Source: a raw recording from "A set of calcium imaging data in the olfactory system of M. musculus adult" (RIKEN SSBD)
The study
The collection holds two-photon GCaMP recordings from living adult mice, covering sensory neurons, their axon terminals in olfactory bulb glomeruli, and mitral/tufted cells. It compares activity during nasal airflow (natural, pulsed or continuous) and during odors at several dilutions.

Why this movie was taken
It is one trial of a series with guaiacol or acetophenone under periodic or continuous airflow. Here the label indicates guaiacol 1:1000 with periodic airflow, one artificial sniff per 0.6 s. The signal is thought to come from mitral/tufted cell dendrites in glomeruli (inferred); the GCaMP variant is not recorded. Both panels show the same 509 x 24 µm strip, 0.66 µm per pixel. Top: fluorescence in gray. Bottom: dF/F against the mean of 47-52 s; black no change, red +30%, yellow +80%, white +150% or more, blue -25%, cyan -50%. The 207 frames, 0.106 s apart, cover 47.0 to 68.8 s of a 76 s recording; no clock is printed. Odor onset, about 54 s, is inferred, not recorded; offset is not given. Each frame averages 3 scans, leaving about 6 frames per sniff. The dF/F is blurred (4 µm), without offset subtraction, and motion and bleaching are uncorrected.

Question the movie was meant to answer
Does the calcium signal along this strip change with the airflow pulses or the odor, and if so where, when and in which direction?

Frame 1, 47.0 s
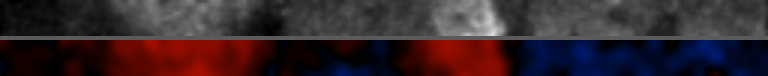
The strip crosses the glomerular layer of a living mouse's olfactory bulb. In each glomerulus, axons of sensory neurons sharing one odorant receptor release glutamate onto tuft dendrites of mitral and tufted cells, while periglomerular and short-axon cells shape that input through inhibition. GCaMP, probably in the mitral/tufted dendrites, reports calcium entering through glutamate receptors and voltage-gated channels, so it follows excitation with a lag. Work elsewhere shows that many olfactory sensory neurons also respond to airflow pressure, so even clean air can drive the bulb at the sniff rhythm. Here air is pulsed every 0.6 s, and guaiacol will test whether odor adds to, reshapes or suppresses that drive.

At 47.0 s, well before the inferred odor onset, the strip is already unevenly active. Dendrites in a broad patch and in the compact, brightest patch sit roughly 15-25% above their own baseline mean, whereas the neighbouring neuropil beyond the compact patch is slightly below its mean. The two raised patches are probably separate glomeruli, with dimmer neuropil between them near baseline. They may be caught near the peak of an airflow response, with the lowered region out of phase or inhibited, but spontaneous activity or tissue motion could look the same in one frame.

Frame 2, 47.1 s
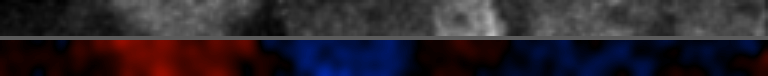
The glomeruli are not rising and falling together. Within a tenth of a second, about a sixth of a sniff, calcium in the compact patch drops from roughly 16% above its mean almost to baseline, while the broad patch stays raised. The neuropil between them, near its mean a moment ago, now sits below it along most of its length, so it is probably a glomerular territory of its own rather than passive background. Beyond the compact patch the neuropil is still slightly low, though less evenly so.

If this is airflow drive, the compact glomerulus is probably leaving its peak earlier than the broad one, as when each has its own input timing and local inhibition. The dip between them could be the trough of that rhythm or active inhibition. A fall this quick is probably within reach of a fast GCaMP, and the tissue does not shift sideways between the two frames, but axial motion could add to it; only a repeat every 0.6 s would tie it to the pulses.

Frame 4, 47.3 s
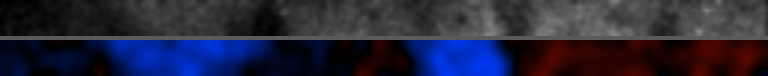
Calcium falls steeply in both previously raised glomeruli, while the neuropil on either side of the compact one moves the opposite way. The compact glomerulus, already falling, drops from near its mean to about 20% below. The broad one follows by a fraction of a frame, from about 11% above at 47.1 s to 17% below, and both are lowest in the same frame. The territory between them dips further, then returns to about its mean, and the neuropil beyond the compact glomerulus climbs slightly above its own.

This staggered order fits glomeruli driven by airflow at different phases: as receptor input wanes in one, its dendrites probably clear calcium while others begin to be excited. The intermediate dip was brief, so it looks more like a trough than lasting inhibition. Dark gaps and the small dark spot within the compact glomerulus stay in place, which argues against sideways motion. Axial motion could still contribute, though it would have to raise some territories while lowering others.

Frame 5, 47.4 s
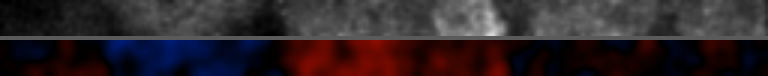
Excitation appears to return to the compact glomerulus: its dendrites go from about 20% below their mean to roughly 6% above in one frame. The territory beside it, at its trough two frames ago, climbs further to about 12% above. The broad glomerulus also rises but remains about 6% low, making it the last to recover. The neuropil beyond the compact glomerulus slips back to about its mean, ending its brief rise.

The neighbouring territory thus leads, the compact glomerulus follows and the broad one lags slightly, as expected if each receives airflow-driven input at its own phase. A fresh pulse of receptor glutamate probably reopened calcium entry into these tufts. The quick rebound argues against lasting inhibition of the compact glomerulus and fits a 0.6 s cycle, though a full period has not yet passed. Calcium entry can rise this fast, but axial motion could exaggerate the jump.

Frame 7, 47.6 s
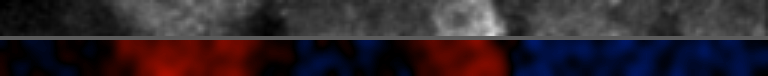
The glomeruli complete what looks like one full airflow cycle, ending at 47.6 s in nearly the state they showed at 47.0 s, one pulse period earlier. The broad and compact glomeruli are again about 12-13% above their means, the territory between them is back just below its mean, and the neuropil beyond the compact one is about 5% low.

The excitation peaks in sequence: the intermediate territory at 47.4 s (about 12%), the compact glomerulus at 47.5 s (about 18%), and the broad one, swinging up from about 17% below, highest at 47.6 s though little above its level one frame earlier. The first step is about 0.1 s, a sixth of a sniff; the second may be shorter than one frame. Such delays fit pulse-driven receptor input reaching each set of tufts at its own time, probably shaped by local inhibition.

This return favours rhythmic drive over noise or sustained inhibition. One repeat is still thin evidence, and pulse-locked tissue movement would also recur, though it would have to affect neighbouring glomeruli at different times.

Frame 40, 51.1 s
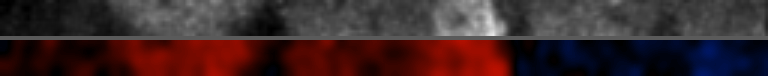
About six airflow pulses later, still before the inferred odor onset, the glomeruli keep the same rhythm without clear growth or fading. In the latest cycle, calcium falls first in the intermediate territory. The compact and broad glomeruli then drop together to about 20% below their means at 50.9 s, when the neuropil beyond the compact one is highest, about 10% up. Recovery is staggered: the intermediate territory peaks near 51.0 s at about 15%, then the compact glomerulus reaches about 18% at 51.1 s, with the broad one rising from its mean to about 15%.

The recurring order strengthens the case for airflow-locked input, with each set of tufts probably set to its own phase by receptor input and local inhibition. Across these clean-air sniffs the intermediate territory leads the compact glomerulus by about 0.10 s and the compact leads the broad by only about 0.03 s. In companion trials with continuous airflow the same glomeruli show almost no 0.6 s rhythm (about 1% against 12-18% here), so it depends on the pulses. Troughs below a cycle-averaged mean need not mean inhibition; they may be calcium clearing between pulses. This is the clean-air pattern to compare with odor.

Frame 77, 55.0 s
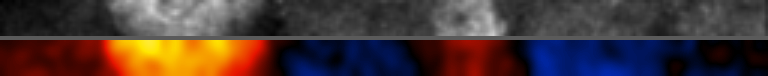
Guaiacol has probably reached the sensory neurons by now, because the dendrites respond far beyond their clean-air rhythm and each glomerulus responds differently. In the 54.4-55.0 s sniff, the intermediate territory jumps first, from slightly below its mean to about 75% above within one frame, then falls back below it by 55.0 s. The broad glomerulus starts in the same frame but climbs to about 145% or more at 54.7-54.8 s, near the top of the scale, and is still near 65% at 55.0 s. The compact one starts a frame later and reaches nearly 40%, about twice its clean-air peak, so guaiacol excites it too. Dim neuropil on the outer side of the broad glomerulus rises by about 45%, peaking at 54.6 s, before the broad one, so it is probably a responsive territory of its own.

The broad glomerulus now precedes the compact one, so odor changes timing as well as size. Its receptor is probably well matched to guaiacol, while fast local inhibition may curtail the intermediate response. Beyond the compact glomerulus, neuropil falls about 12%, deeper than its usual clean-air dip of 5-8%, perhaps through lateral inhibition. Axial motion cannot easily explain such large, selective rises.

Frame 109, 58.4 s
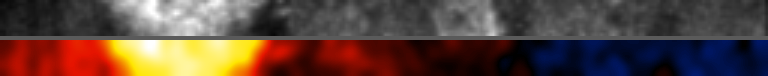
Guaiacol still drives the dendrites at the sniff rhythm, but the compact glomerulus has lost its early excitation. Its peaks hold at about 40% for the first two odor sniffs, then shrink sniff by sniff, through about 30, 20 and 12%, to about 5% now, below its clean-air 18%, while its troughs sink to about -18% at 58.1 s. This gradual loss fits sensory adaptation or growing inhibition from strongly driven neighbours. Focus drift is unlikely, because its fine structure is unchanged and the same decline appears in a repeat guaiacol trial.

The broad glomerulus does not fade with it. It keeps peaking at about 140% or more (58.2-58.3 s) and falls only to about 55% at 58.0 s, far above its clean-air trough of about -17%. Its receptor input probably outlasts each pulse, and calcium may not clear before the next. The intermediate territory still resets fully, from slightly below its mean at 58.0 s to nearly 50% by 58.2 s: less than its first odor response, but more than three times its clean-air peak on every sniff. Small spots beside the broad glomerulus, present since clean air, rise with the odor and keep some of the rise through the trough.

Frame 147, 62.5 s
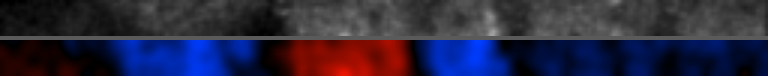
Guaiacol's strong excitation has ended abruptly, and the broad glomerulus has fallen below its clean-air state. Its tenth large odor pulse peaked near 60.1 s, its calcium was back at the mean by 60.8 s, and its dendrites stay about 15-20% below through the whole 61.8-62.5 s sniff, with almost no pulse response. Airflow is evidently still arriving, because the intermediate territory keeps cycling from about 19% to just below its mean and back, a swing close to its clean-air one. The odor has probably ended: ten pulses with little decline and then a sudden stop do not look like gradual adaptation.

The broad glomerulus's sensory neurons may be adapted to airflow as well as odor, or lingering periglomerular inhibition could blunt them. In companion guaiacol trials with continuous airflow, this glomerulus sits only 6-8% below its mean at this stage, so much of its deficit here is probably the missing pulse-driven calcium. The compact glomerulus still pulses weakly, between about -12% and -30%. Because it was excited at first and then declined during the odor, adaptation is as plausible there as persistent lateral inhibition. The intermediate territory's preserved rhythm argues against a uniform loss from bleaching or drift.

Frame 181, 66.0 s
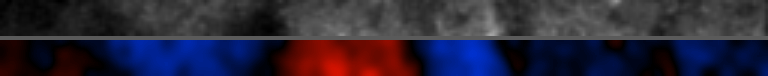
The bulb keeps its airflow rhythm, but the guaiacol aftereffect has hardly lifted some six pulses later. The broad glomerulus stays below its clean-air mean throughout the 65.4-66.0 s sniff. Its dendrites now show a faint pulse, from about -10% at 65.6 s to about -20% at 65.8-65.9 s, a third of the clean-air swing. The compact glomerulus swings between about -13% and -31%, roughly half its clean-air swing.

The intermediate territory again peaks first (65.4 s), then the compact glomerulus (65.5 s) and, weakly, the broad one (65.6 s). The timing is not quite the clean-air one, however: over the sniffs since odor, the compact glomerulus follows the intermediate territory by about 0.14 s instead of 0.10 s, and the compact and broad peaks nearly coincide. Input or tuft excitability is therefore probably still altered in both strength and timing. Sensory-neuron adaptation or slow inhibition remain the likely causes.

The intermediate territory still reaches about 20%, and the neuropil beyond the compact glomerulus still rises slightly as its neighbour bottoms out at 65.8 s. Bleaching is a poor explanation, since equally long acetophenone trials leave the compact and broad glomeruli near their starting level and swing.

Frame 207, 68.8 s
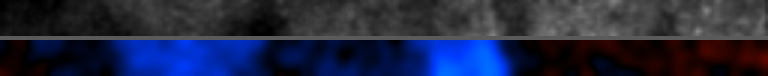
The odor-affected glomeruli are slowly regaining their airflow drive. In this sniff the compact glomerulus's dendrites swing from about -33% at 68.3 s to about -5% at 68.5-68.6 s, wider than the earlier -31% to -13% and about three quarters of the clean-air range. The broad glomerulus swings from about -24% to -6%, roughly half its clean-air range. Both have widened gradually over the sniffs since odor, so this is not one odd cycle, yet the compact glomerulus's average level has not recovered and remains about 20% low. Pulse drive is thus returning before resting calcium. Fading adaptation or inhibition could restore the swing, while something slower, perhaps persistent inhibition or evoked blood flow absorbing light, holds the level down.

The neuropil beyond the compact glomerulus peaks first (about +8-10%, 68.3 s), then the intermediate territory (about +17%, 68.4 s), the compact glomerulus and the broad one (68.6 s). That neuropil probably has its own early sniff phase, as in clean air, so its ordinary dips need not be lateral inhibition.

Overall, airflow paces this strip, while guaiacol strongly excites the broad glomerulus, boosts the intermediate one on every odor sniff, excites the compact one only at first, and leaves the broad and compact ones depressed.

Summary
In each glomerulus, sensory axons sharing a receptor excite mitral/tufted tufts, and local interneurons shape that input. GCaMP, probably in the tufts, shows calcium entering with each excitation and clearing between pulses.

In clean air (47.0-54.3 s) the glomeruli cycled about every 0.6 s, each at its own phase: the intermediate territory led, the compact glomerulus followed about 0.10 s later, and the broad one about 0.03 s after that. The neuropil beyond the compact one ran nearly opposite to it.

At about 54.5 s, probably as guaiacol arrived, the broad glomerulus surged to about 145% or more and moved ahead of the compact one. The intermediate territory jumped to 75%, then reached 40-50% on every odor sniff, resetting between them. The compact glomerulus doubled its peak to about 40% for two sniffs, then declined sniff by sniff to below its clean-air peak by about 57 s. The broad glomerulus gave ten large pulses with little decline, then stopped abruptly near 60.4 s, which favours odor offset over gradual adaptation.

Afterwards the broad and compact glomeruli stayed depressed. Their pulse swings partly recovered by 68.8 s, but the compact one's average level stayed about 20% low, while the intermediate territory kept pulsing.

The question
Yes: calcium follows both airflow and odor, and the effect depends on the glomerulus. Airflow modulates the compact and broad glomeruli by about 16-18% either way, the intermediate territory by about 12% and the neuropil beyond the compact one by about 6%, at different phases (47.0, 47.4 and 51.1 s). Continuous-airflow trials of the same strip show almost no such rhythm in clean air. Guaiacol strongly raises the broad glomerulus from about 54.5 to 60.4 s (55.0, 58.4 s), raises the intermediate territory's peaks throughout, and first raises, then lowers, the compact one's. Dim neuropil outside the broad glomerulus also rises. Broad and compact then fall below baseline (62.5-68.8 s).

The excitation is answered clearly. The decreases are real features of guaiacol trials: a repeat shows the same, and equally long acetophenone trials end with both glomeruli near their starting level, which argues against bleaching. Their cause is open. There is no sideways drift, but axial motion is not measured, and pulse and valve times are not recorded.

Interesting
1. Neighbouring glomeruli hold different phases in clean air. The compact-to-broad delay is shorter than a frame yet recurs throughout and in the repeat trial. It could reflect receptor-specific airflow sensitivity or local inhibition; work elsewhere attributes part of odor-free sniff locking to mechanosensation (PMC7378796). I am confident of the order, less of the cause. Test: image axon terminals and tufts together, faster, with recorded pulse times, and vary the airflow.

2. Guaiacol moves the broad glomerulus from lagging the compact one by about 0.03 s to leading it by about 0.05-0.08 s, in this trial and its repeat, so timing might carry odor identity. Confidence in the shift is good, in its meaning moderate, since large signals cross a threshold sooner. Test: repeat across dilutions and compare half-rise times after deconvolving the calcium signal.

3. The depression after odor does not simply track prior excitation: the intermediate territory was boosted on every sniff and is spared, while the less excited compact one stays low. Under continuous airflow the broad glomerulus returns almost to baseline after guaiacol, but the compact one still falls 13-18% below. The broad one may therefore mainly lack airflow drive, as sensory adaptation could cause, while the compact one's lowered level needs something else, perhaps lasting lateral inhibition, which in other work reaches a neuron from only a few surrounding glomeruli (PMC6367436). Confidence is low to moderate. Test: add a calcium-insensitive reference label, image axon terminals after odor, and block GABA receptors locally.

